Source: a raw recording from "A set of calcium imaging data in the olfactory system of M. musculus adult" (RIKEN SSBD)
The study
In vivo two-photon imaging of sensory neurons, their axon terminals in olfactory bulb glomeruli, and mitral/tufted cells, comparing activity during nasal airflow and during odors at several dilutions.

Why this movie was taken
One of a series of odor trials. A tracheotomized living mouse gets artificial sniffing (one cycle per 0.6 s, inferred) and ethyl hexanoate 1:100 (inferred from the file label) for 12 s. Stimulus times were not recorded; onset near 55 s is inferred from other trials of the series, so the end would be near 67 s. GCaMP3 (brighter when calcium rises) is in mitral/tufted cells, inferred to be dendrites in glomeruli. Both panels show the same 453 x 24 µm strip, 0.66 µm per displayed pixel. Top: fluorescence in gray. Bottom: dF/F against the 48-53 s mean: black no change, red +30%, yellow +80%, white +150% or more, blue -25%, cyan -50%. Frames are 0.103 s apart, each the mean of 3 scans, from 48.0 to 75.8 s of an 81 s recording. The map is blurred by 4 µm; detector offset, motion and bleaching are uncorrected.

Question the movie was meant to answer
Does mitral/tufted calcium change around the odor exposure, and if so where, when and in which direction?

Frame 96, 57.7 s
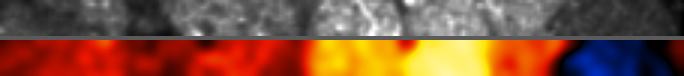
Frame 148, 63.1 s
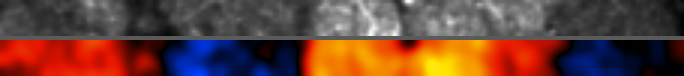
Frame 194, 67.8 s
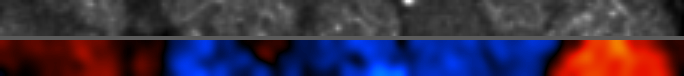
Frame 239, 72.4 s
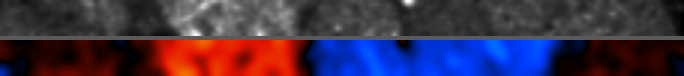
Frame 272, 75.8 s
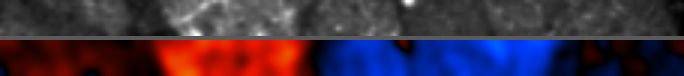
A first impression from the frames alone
A sniff-locked response re-emerges and grows for more than 5 s, starting about 3.5 s after the inferred odor end. Seen: from about 70.5 s each sniff gives a larger pulse, about +6%, +15%, +26%, over +30%, reaching +54% near 75 s. Before odor, airflow moved this glomerulus only about 5% either side of its mean. Its neighbour stays about 20% low behind a sharp border. Thinning odor should normally give shrinking pulses. Inference: release from block as residual odor falls back into the working range would turn falling concentration into rising output, an off-response that encodes clearance. A sensitized airflow response or released inhibition are alternatives. The clip ends before the response turns over.

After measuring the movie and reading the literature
Silenced smell glomerulus revives seconds after odor ends
In a mouse smelling a strong fruity odor, one smell-processing unit responded briefly, fell silent while the odor was still on, and about three seconds after the odor ended began to respond again to each sniff, growing well above its starting level in all four trials; why is not settled.

The cause could not be tested: there is no odor trace, stopped sniff, clean-air switch or lower dilution. What follows separates the event, which is firm, from its mechanism, which is not.

Seen: one glomerulus of six regions, in 4 of 4 trials of one field. When ethyl hexanoate arrives near 55 s it brightens strongly (+102% in the main movie), but within about 4 s, odor still present, it falls to baseline and then below. Its sniff beat nearly vanishes: amplitude 4.9% in airflow, 16% early in odor, 0.8% just after. About 2.9 s after the odor response ends elsewhere (2.5-3.0 s across trials) the beat returns. Sniff peaks run 7, 15, 26, 35, 39, 39, 46, 48, 53%; maxima in the other trials are 44-47%. Before odor the same smoothed measure never passes +5%.

Could processing have made it? Averaging three scans and a 4 um blur cannot create a rise lasting over 5 s in one glomerulus. The gray panel shows it too, motion is at most one pixel, and neighbours do not follow. The excerpt does matter in one way: it stops at 75.8 s of 81 s, so the turnover is unknown. The missing offset subtraction affects size, not sign.

Untested: why. Block at high odor followed by drive from residual odor predicts odor-like timing within the sniff on return, sliding back as odor thins. My first measurement suggested a large advance, 0.12-0.24 cycle, but small errors in sniff frequency could build up over 25 s. Compared with simultaneous neighbours N and Q, the advance is 0.07-0.14 cycle at 70-72 s and 0.05-0.10 at the end, in 4 of 4 trials. That is real but smaller than the 0.22-0.25 early in odor against N, and the slide back against N appears in 3 of 4 trials, not the main movie. Against the right-hand region in trial 6 the late advance is only 0.03. The right-hand region's prompt release near 67 s also says most odor effect has gone. So residual odor is favoured only slightly (about 40%) over rebound or a sensitized airflow response (35%) and slow release of inhibition or feedback (22%). For it: loss of even the airflow response, and two-fold overshoot on return.

Nearest print: inverted OFF responses and rebound excitation in mitral/tufted glomeruli (PMC13066794), and outputs falling at high concentration (PMC11908152). What may be new is the excited-silenced-revived sequence in a single glomerulus with loss and return of sniff locking. The source paper could not be opened and may plot it. I call it a new case of a known kind.

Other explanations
1. Rebound or sensitized airflow response, without odor (about 35%). For: this glomerulus responds to airflow before odor; N's airflow modulation also creeps back from 0.3-1.0 to 5.1-6.0; late timing is nearer airflow than odor; raised excitability can advance phase. Against: two-fold overshoot in only one of six regions. Not excluded.
2. Slow release of bulbar inhibition or cortical feedback (about 22%). For: rebound after suppression is described in M/T glomeruli (PMC13066794). Against: visible odor-excited neighbours shut off by about 67.5-68 s, about 2 s or more before the rise, and N partly recovers alongside. Unseen glomeruli remain possible.
3. Spontaneous state change (about 2%). Against: similar lag in 4 of 4.
4. Motion, bleaching, light leak or display (about 1%). Against: checks.

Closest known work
- Nearest: PMC13066794, opened in parts: mouse mitral/tufted glomeruli after 5 s odors show OFF responses inverted relative to ON, lasting seconds, with rebound excitation after suppression; release of inhibition is proposed. Same: post-odor excitation in M/T glomerular dendrites. Left as new: the sequence excited, silenced during odor, revived 2.5-3.0 s after odor in one glomerulus, with loss and return of sniff locking; I did not meet it in the passages read.
- PMC11908152, opened in part: M/T outputs that fall at high concentration, mainly in sensitive glomeruli. It would predict a rise as odor thins. Differs: steady concentrations and an inhibition model in the passages read.
- PMC4585128, opened in part: prolonged odor habituates glomeruli for minutes, attributed to peripheral adaptation, citing Lecoq 2009 (PMC6666444, could not be opened). No overshoot in the passages read.
- PMC3578271, opened in part: transient OFF responses of juxtaglomerular cells; different cell type.
- PMC6397952, opened in part: M/T cells signal concentration decrements sniff by sniff; shorter time scale.
- PMC4672005 (28), PMC3610170 (33), PMC9352350 (24), PMC5890244 (25), PMC12236928 (32, no match): opened in part; nothing like it in the passages returned.

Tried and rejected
Motion, saturation, repeated frames, spillover: rejected. Release from visible neighbours as the immediate trigger: disfavoured by timing. Spread from one edge: not found, columns rise within about 1 s. First phase fit without growing amplitude was replaced, and that in turn by a comparison with simultaneous neighbours because a sniff-frequency error could accumulate over 25 s; this halved the phase shift and removed the drift in the main movie. Trial 5 could not be opened.

